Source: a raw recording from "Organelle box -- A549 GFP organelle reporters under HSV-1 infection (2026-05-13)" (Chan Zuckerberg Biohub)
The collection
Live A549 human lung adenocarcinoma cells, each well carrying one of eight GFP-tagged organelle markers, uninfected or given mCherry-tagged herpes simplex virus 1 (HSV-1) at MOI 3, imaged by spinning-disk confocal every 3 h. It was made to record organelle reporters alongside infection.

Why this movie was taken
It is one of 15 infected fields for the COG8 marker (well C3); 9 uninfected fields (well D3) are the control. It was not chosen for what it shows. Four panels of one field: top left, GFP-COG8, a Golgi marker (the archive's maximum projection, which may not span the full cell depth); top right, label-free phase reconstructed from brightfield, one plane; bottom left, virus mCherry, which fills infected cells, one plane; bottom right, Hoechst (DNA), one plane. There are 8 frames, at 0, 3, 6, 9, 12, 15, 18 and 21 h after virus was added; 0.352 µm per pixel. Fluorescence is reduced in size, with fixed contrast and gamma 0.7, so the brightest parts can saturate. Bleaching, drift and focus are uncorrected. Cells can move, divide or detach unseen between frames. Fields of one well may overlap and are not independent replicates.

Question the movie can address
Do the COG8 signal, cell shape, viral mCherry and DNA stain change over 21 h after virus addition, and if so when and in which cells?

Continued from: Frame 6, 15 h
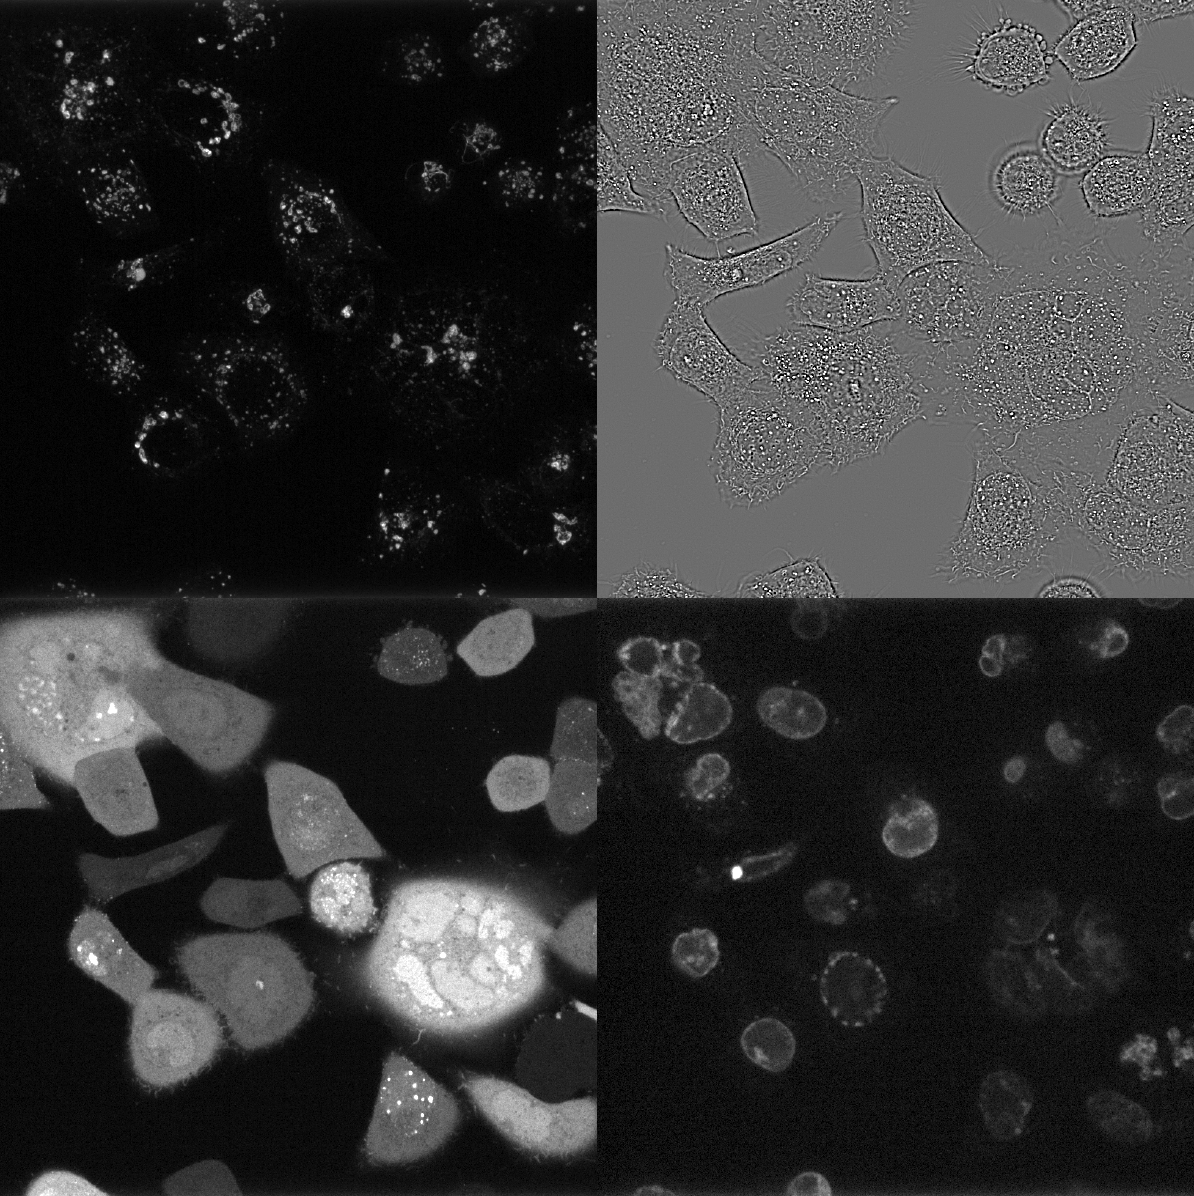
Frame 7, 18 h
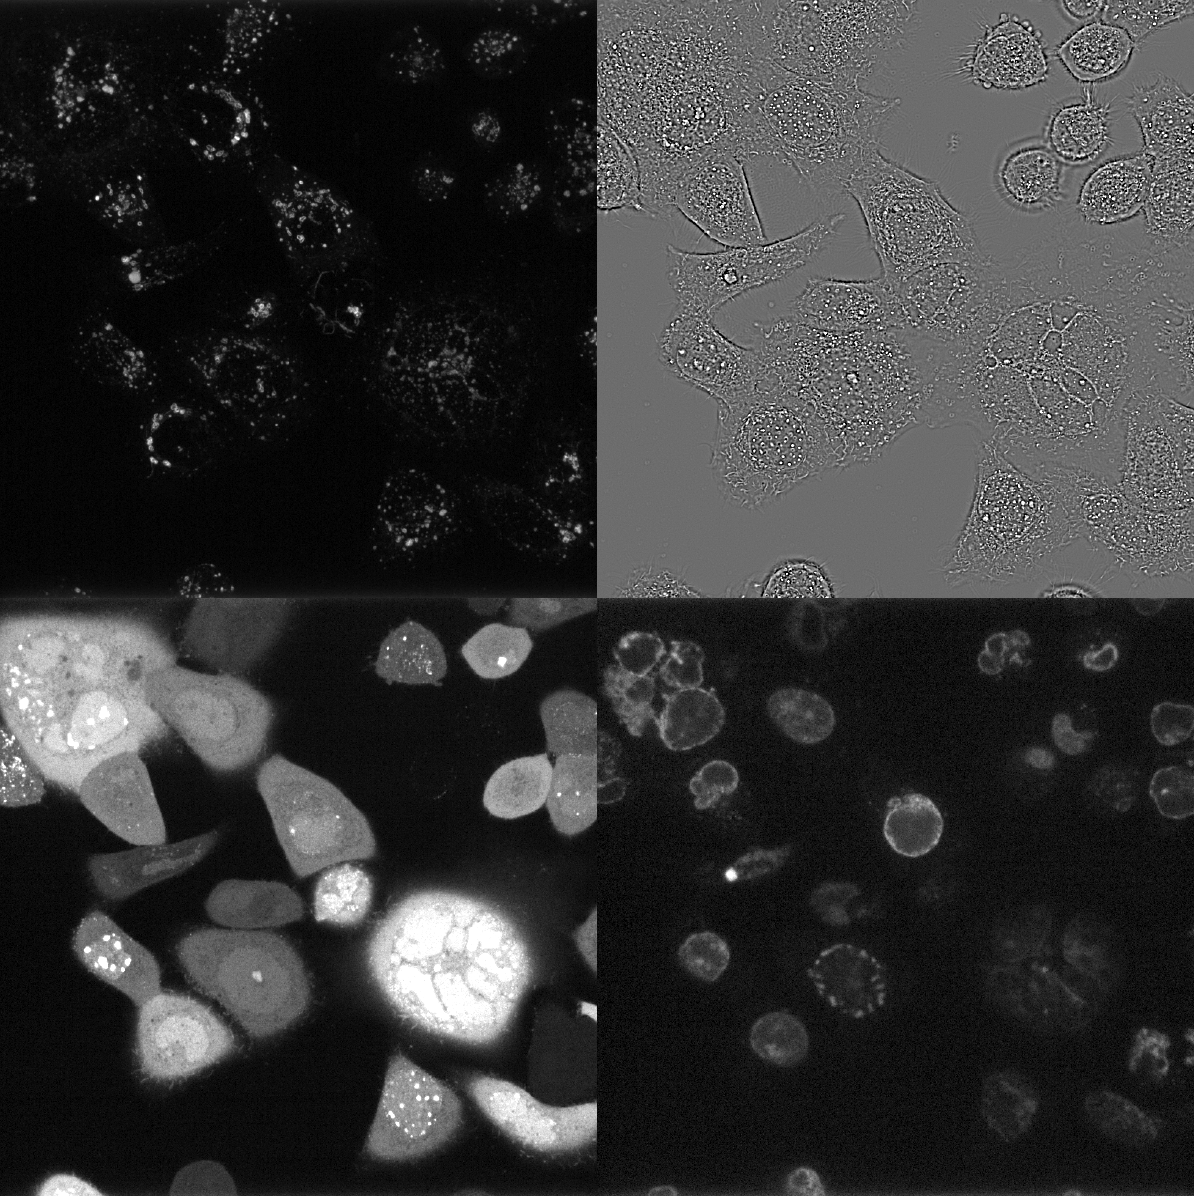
Infection is now in a late nuclear phase, and Golgi breakup has reached the large multinucleate cell. Its several compact COG8 clusters have dispersed into fine puncta among the nuclei. Those nuclei have swollen into tightly packed, radially arranged compartments saturated with mCherry, while their Hoechst stays faint. Crowding by the enlarged nuclei and loss of microtubule organization could both scatter the Golgi.

The spread cell above it has lost its internal DNA clumps, leaving a thin rim with one cap, and brighter nuclear mCherry foci have appeared. Its COG8 bodies now ring more of the nucleus. This cell followed its own order: its COG8 was already scattered when it was rounded, before a DNA rim was visible, then partly regathered and opened again. In the central cell, the DNA rim has split into separate clumps while the nucleus has grown by about a fifth, which may stretch the displaced chromatin apart. Nuclear foci have enlarged in the first positive cell, and one has appeared in a small upper-right cell.

The cell beside the upper-left fused one remains dimmer across a sharp border after 3 h, so overlap or simple contact is likelier than fusion. Most cells remain attached.

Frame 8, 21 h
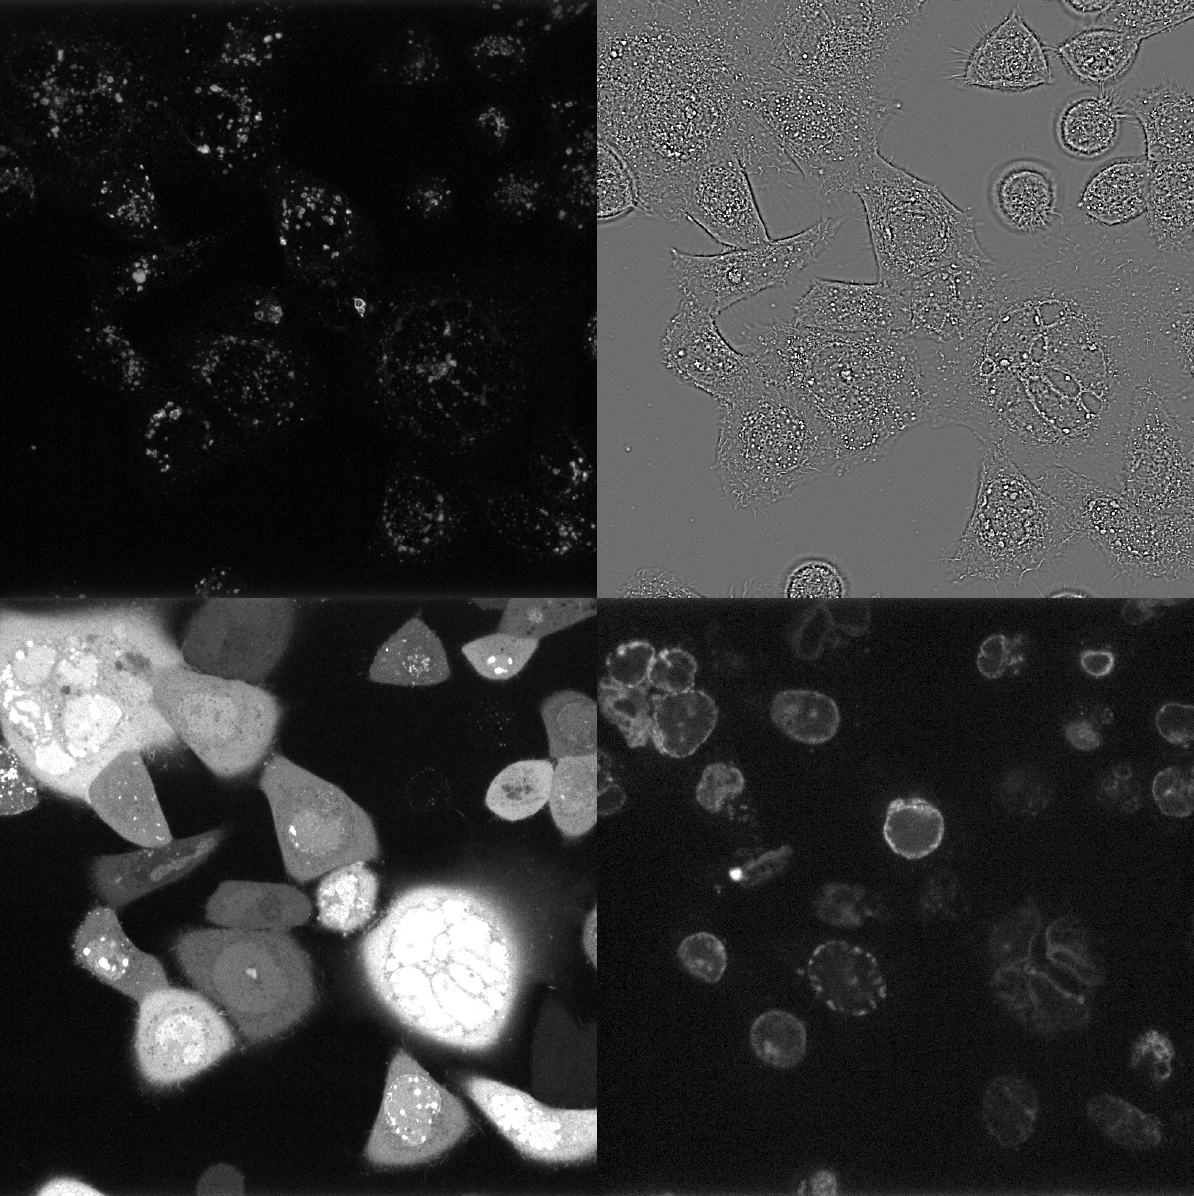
Infection is still deepening inside nuclei that remain attached to the dish, with reporter gathering into larger nuclear bodies in some cells. In the upper-left fused cell, scattered foci over the crumpled nucleus have given way to elongated mCherry bodies, probably by coalescence or growth of aggregates. Foci have also grown in the spread cell above the large multinucleate one and multiplied in the small upper-right cell. The central cell's single focus and beaded DNA rim barely changed, so cells reach this stage at different rates.

Golgi breakup has advanced in the cell bordering the fused one: its COG8 arc has dispersed into separate bodies around the nucleus. It remains dimmer than its neighbour, further favouring overlap over fusion.

Two rounded cells near the upper right stay almost mCherry-negative while their Hoechst weakens or blurs. They may be dying or lifting out of the imaged plane. One of them still holds its COG8 in a single cluster, in contrast to the scattered puncta of its mCherry-positive neighbour. Most brightly infected cells have not detached by 21 h. In two uninfected control fields, cells by this time had grown to a continuous sheet with mostly compact COG8, which ties the Golgi breakup more closely to infection.

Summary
HSV-1 replicates its DNA in the nucleus and uses Golgi-derived membranes for glycoprotein processing and envelopment. At 0 h, most A549 cells kept COG8 in a compact juxtanuclear ribbon or arc and had smooth nuclei. One cell made mCherry by 3 h, at least five by 6 h, over a dozen by 9 h and nearly the whole field by 12 h. From 6 h, chromatin moved to a peripheral rim, probably displaced by replication compartments, as described in other HSV-1-infected cells [PMC6832731]; in the central cell it became beaded by 12 h and the nucleus kept enlarging. COG8 broke into rounded bodies and then puncta, in the first positive cell by 3 to 6 h and across the field mainly from 9 to 18 h. The order varied: the first cell's COG8 broke up while its nucleus looked intact, whereas the elongated upper-left cell kept a ribbon until 12 h despite marginated DNA. Many cells rounded or blebbed around 6 h; several later respread. mCherry formed nuclear foci by 6 h in the first cell and by 9 h in another, and in more cells from 15 h. Most infected cells remained attached at 21 h.

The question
All four readouts changed. mCherry rose from 3 h, in different cells at different times. Chromatin margination spread mainly from 6 to 12 h. Separate COG8 pieces numbered about 55 to 65 up to 6 h, doubled by 9 h and exceeded 300 by 18 h. Cells covered about 0.8 of the field at first, 0.7 from 6 to 12 h and slightly more afterwards. Two uninfected fields behaved differently: cells divided and spread to near-full coverage, kept mostly compact COG8 and showed no wave of hollow, rimmed nuclei. Two other infected fields repeated the Golgi breakup and cell retraction. COG8 signal fell by nearly 60% here but by about 15% in the controls, so bleaching alone does not explain it, although the controls also gained cells. The changes therefore belong to the infected well, and within it scattered COG8 goes with mCherry in the upper-right trio of rounded cells. Infected and uninfected cells come from one well each, so a well effect is not fully excluded. Hoechst dimmed in the controls as well, so its overall level says little. Some remodelling preceded detectable mCherry, and two weakly positive lower-right cells had lobed DNA from 12 h with COG8 still partly clustered.

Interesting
1. The two large multinucleate cells became the brightest for mCherry. One by 6 h and the other by 12 h filled ground previously held by separate cells, so fusion is likely, though the moment was not caught and some nuclei were shared beforehand. Fusion may pool viral genomes, or infection may favour cells already multinucleate; cell thickness also adds signal. Imaging every few minutes with a membrane dye, with and without antibody blocking gB or gD, would test it.

2. mCherry formed nuclear bodies from 6 h, some of which grew or elongated by 21 h, although the reporter was described as a cell fill. They could mark replication or assembly sites, or aggregated reporter. The bodies are clear and recur in another infected field; their identity is unknown. Staining for ICP8 and VP5, plus photobleaching to measure exchange, would distinguish these.

3. Cells rounded and blebbed around 6 h, some without detectable mCherry, and several respread by 12 to 15 h while others stayed round. Two other infected fields also retracted by 6 to 9 h but two controls did not, so imaging stress shared by both wells is unlikely. A contractile response to virus or to something in the inoculum remains possible. UV-inactivated virus, mock inoculum and a ROCK inhibitor would test it.

